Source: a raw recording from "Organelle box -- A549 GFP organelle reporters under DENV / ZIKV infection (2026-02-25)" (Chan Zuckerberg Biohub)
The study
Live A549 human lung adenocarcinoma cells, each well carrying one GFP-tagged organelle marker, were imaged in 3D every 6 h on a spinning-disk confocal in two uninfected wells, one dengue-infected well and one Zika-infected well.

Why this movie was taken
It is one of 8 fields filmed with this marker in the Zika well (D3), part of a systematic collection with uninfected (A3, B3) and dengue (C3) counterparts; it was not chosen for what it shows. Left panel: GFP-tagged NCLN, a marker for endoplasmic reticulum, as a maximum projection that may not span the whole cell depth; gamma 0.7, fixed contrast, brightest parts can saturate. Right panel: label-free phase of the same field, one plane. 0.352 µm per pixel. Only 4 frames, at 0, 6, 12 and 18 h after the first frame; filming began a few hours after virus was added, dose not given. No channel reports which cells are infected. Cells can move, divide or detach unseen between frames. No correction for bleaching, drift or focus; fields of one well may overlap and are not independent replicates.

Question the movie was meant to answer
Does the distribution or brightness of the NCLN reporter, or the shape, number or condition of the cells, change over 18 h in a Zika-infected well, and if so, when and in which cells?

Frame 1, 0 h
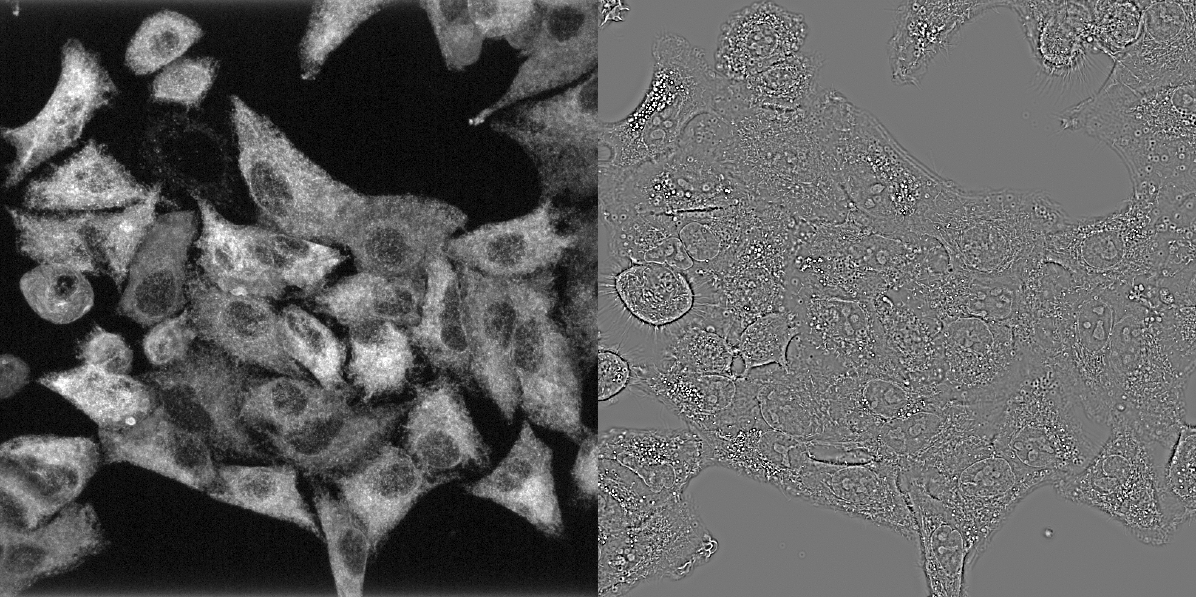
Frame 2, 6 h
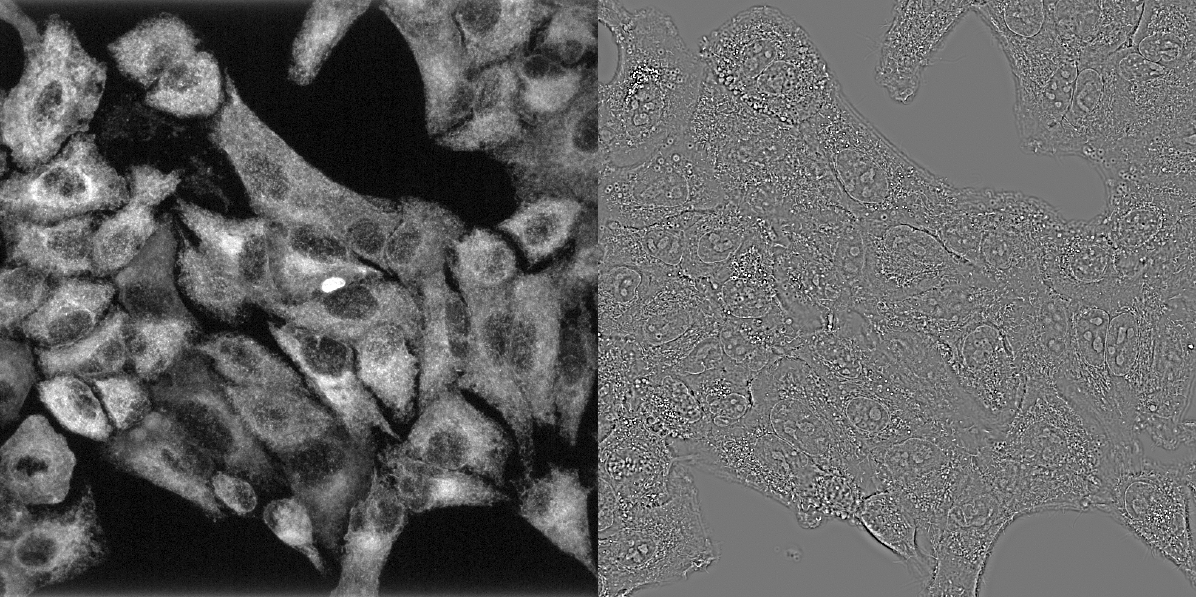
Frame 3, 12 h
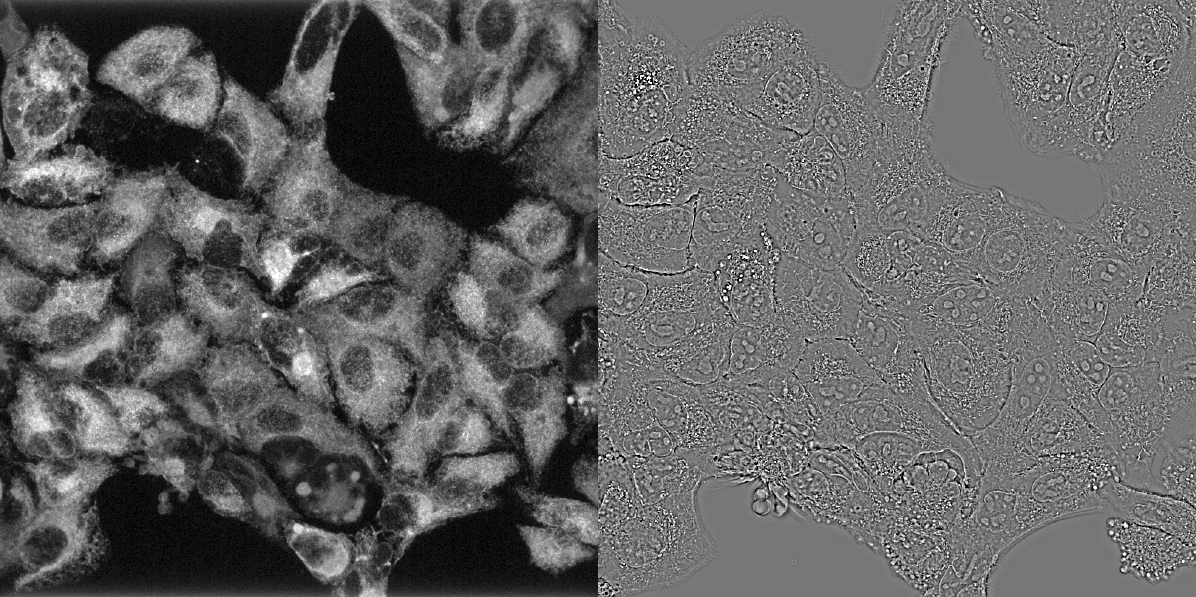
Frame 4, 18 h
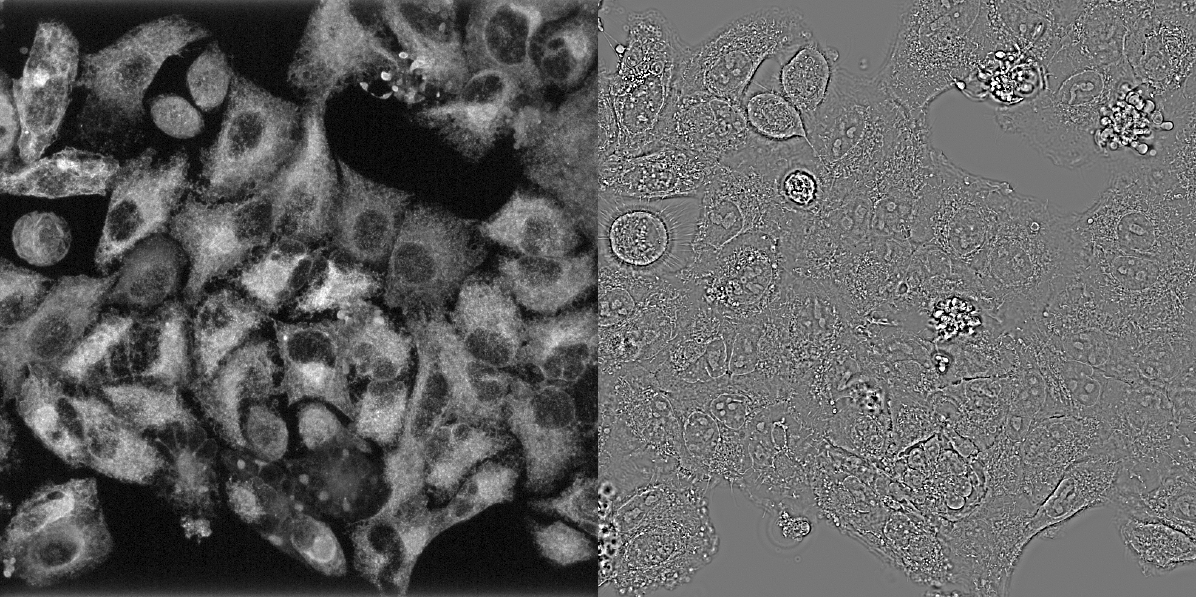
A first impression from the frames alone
Flat ER-dim cell becomes a large NCLN-poor cavity holding labelled round bodies, then persists: vacuolation or cell engulfment. Seen: at 6 h a broad dim mesh occupies this site and compact labelled cells lie beside it. At 12 h a sharply bounded dark region contains bright round bodies, with lobes in phase. At 18 h the region is still dark and lobed, without obvious lysis. Known: Zika can cause ER-derived vacuoles in some cell types, and epithelial cancer cells can engulf living or dead neighbours. Inference: the labelled bodies could be remains of a brighter neighbour inside a dim host, which fits their being brighter than the host's own ER. Swollen ER would instead place NCLN on the cavity rim. Persistence for at least one interval argues against rapid lysis.

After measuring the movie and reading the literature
Lobed cell with clumped ER, Zika well
In a Zika-infected well, one faintly labelled lung-cell site turned within 6 h into a lobed body with its endoplasmic reticulum label in a central patch and a few round clumps, which looks more like ordinary virus-culture cell damage than one cell swallowing another, although the cause was not tested.

What cannot be tested comes first: there is no viral, membrane, nuclear or death marker, no z-stack, and 6 h between frames. Infection of this cell, the nature of its lobes and its identity from 6 to 12 h are therefore inference.

The reported object is real but is not a simple cavity. At 6 h a flat, weakly labelled cell with its own ER centre occupies the lower edge of the island. At 12 h the dark zone has two parts: a left lobe with a nucleus and an ER patch, and a right unit whose granular ER centre is ringed by smooth phase lobes. Sampled dark lobes have NCLN of 12-17, like the adjacent nucleus (14-18). Four bright bodies (62-113, 3-6 µm) lie among them, and by eye 2 of 4 fill lobes of the same ring. The rim is at background at 21 of 36 angles. At 18 h the unit remains dark and lobed, with smaller, dimmer bodies.

The simplest account is late cytopathic change in the dim cell or two adjoining cells: retraction, lobing, and ER gathered into a centre and clumps (about 55%). Engulfment is weakly supported, since no enclosing host or lost neighbour is shown and the cell's own ER centre (95) was as bright as most bodies. Vacuolation remains open: 0 of 6 dark lobes show a clear NCLN rim, while one ring-shaped bleb does, but a faint rim could be missed. A lobed nucleus is also possible. The maximum projection could place bodies from other depths into the cell; the phase match for 2 of 4 argues against this only for those.

A close match appears in ZIKV_2, and bright bodies in dim cells appear in ZIKV_6. After debris removal, body density rises from 0.8-1.5 to 4.5-5.2 per 10^4 µm2 between 0 and 12 h in 3 of 3 Zika fields. It is 1.0-1.5 at 12 h in 2 uninfected fields, and reaches 1.9 at 18 h in one dengue field. Against this, a broader mask nearly removed the difference, but it also covered ordinary cells and the main case; debris explains part of the 18 h signal; and all Zika fields share one well.

No paper accompanies the record. The nearest opened work shows Zika-driven sparse ER with bright clusters and a perinuclear centre in live HeLa cells (PMC10754076). Juxtanuclear clustering in A549 (PMC13288479) and ER-derived vacuoles (PMC6971992) are also known. What is left is a new example, NCLN bodies within a lobed A549 cell, of known kinds of Zika cytopathology.

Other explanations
1. Vacuolation, ER-derived or other, about 22%. For: smooth dark lobes, known Zika biology. Against: 0 of 6 sampled dark lobes show a clear NCLN rim (excess about 2 units or a steady rise into surroundings), while a ring-shaped bleb used as positive control gives 33 at the rim, 13 inside and 6 outside. Limits: only one of two intended controls gave a clear ring, and a diluted or out-of-focus rim could be missed.

2. Lobed nucleus or micronuclei around the centrosomal region, about 9%. For: radial lobes with NCLN 12-17, like the adjacent nucleus (14-18). Against: no clear nucleoli in the right-hand lobes, labelled bodies in the same ring.

3. Engulfment or entosis, about 6%. For: compact labelled cells adjacent at 6 h, and a gap around the right unit. Against: no single enclosing host or crescent nucleus is established; loss of a neighbour is not shown; the dim cell's own ER centre at 6 h (95) is as bright as most bodies, so a brighter donor is unnecessary. Not excluded, since cells cannot be followed over 6 h.

4. Projection overlap or debris, about 8%. For: GFP is a maximum projection and blebbed dead cells lie on these islands, including over the ZIKV_2 match. Against: 3 of 4 main-case bodies survive debris removal (the fourth was never detected by the screen), and by eye 2 of 4 match phase profiles.

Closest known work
Nearest opened: PMC10754076. In live HeLa cells with an ER reporter, Zika makes the ER network sparser and forms multiple bright ER clusters that merge perinuclearly. Same: sparse ER, clusters, central patch, sizes overlapping its <50 µm2 class. Differs: no retraction or lobes in the passages read; other cell type and reporter; viral proteins stained there, not here.

PMC13288479 (opened): Zika and West Nile replication vesicles cluster at the MTOC as aggresomes in A549. Same cell line and a central cluster; no NCLN or peripheral bodies in the passages read.

PMC6971992 (opened), PMC9555206 (opened), PMC7697661 (opened): summarise Monel et al. 2017 (PMC5470047, not opened) on ER-derived vacuoles and paraptosis-like death; the latter two also report vacuoles in neural progenitors. Same: vacuole-like lobes in a Zika culture. Differs: cell types, origin of the lobes untested here.

PMC7708840 (opened): Zika reorganises the central ER into a dense tubular matrix in U87 cells.

PMC10907354 (abstract only): entosis gives a crescent outer nucleus and a large vacuole; the crescent is not established here.

Left as new: only the description of NCLN-labelled bodies within a lobed A549 cell.

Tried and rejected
- Single empty cavity: rejected; phase shows a nucleus with nucleoli and granular cytoplasm inside.
- Single enclosing host: not supported by the rim profile, though the rim is not at background at 15 of 36 angles.
- Saturation and bleaching: bodies unsaturated; cell median 52 to 46 over 18 h.
- First blob screen without area normalisation counted ordinary ER texture; replaced in a check.
- First debris mask (phase contrast above 38) covered 22-49% of each field, ordinary cells and the main case included. With it the Zika excess at 12 h nearly vanished (1.4-1.8 against 1.0-1.2 in uninfected). It fails the positive control, so it was replaced by a threshold of 60, which masks 1-10% and keeps 3 of 3 detected main-case bodies. A threshold of 70 gave nearly the same counts. The threshold was changed after seeing that result.
- The screen misses 1 of 4 main-case bodies, (357,508), and also marks cell edges and processes in controls.
- Debris removal lowers the 18 h values in ZIKV_3 (3.9 to 2.3) and ZIKV_2 (5.6 to 3.6), so part of the late rise is debris.
- One ZIKV_2 lobe centre was misplaced on a bright body and not used. The first script failed on panel width.

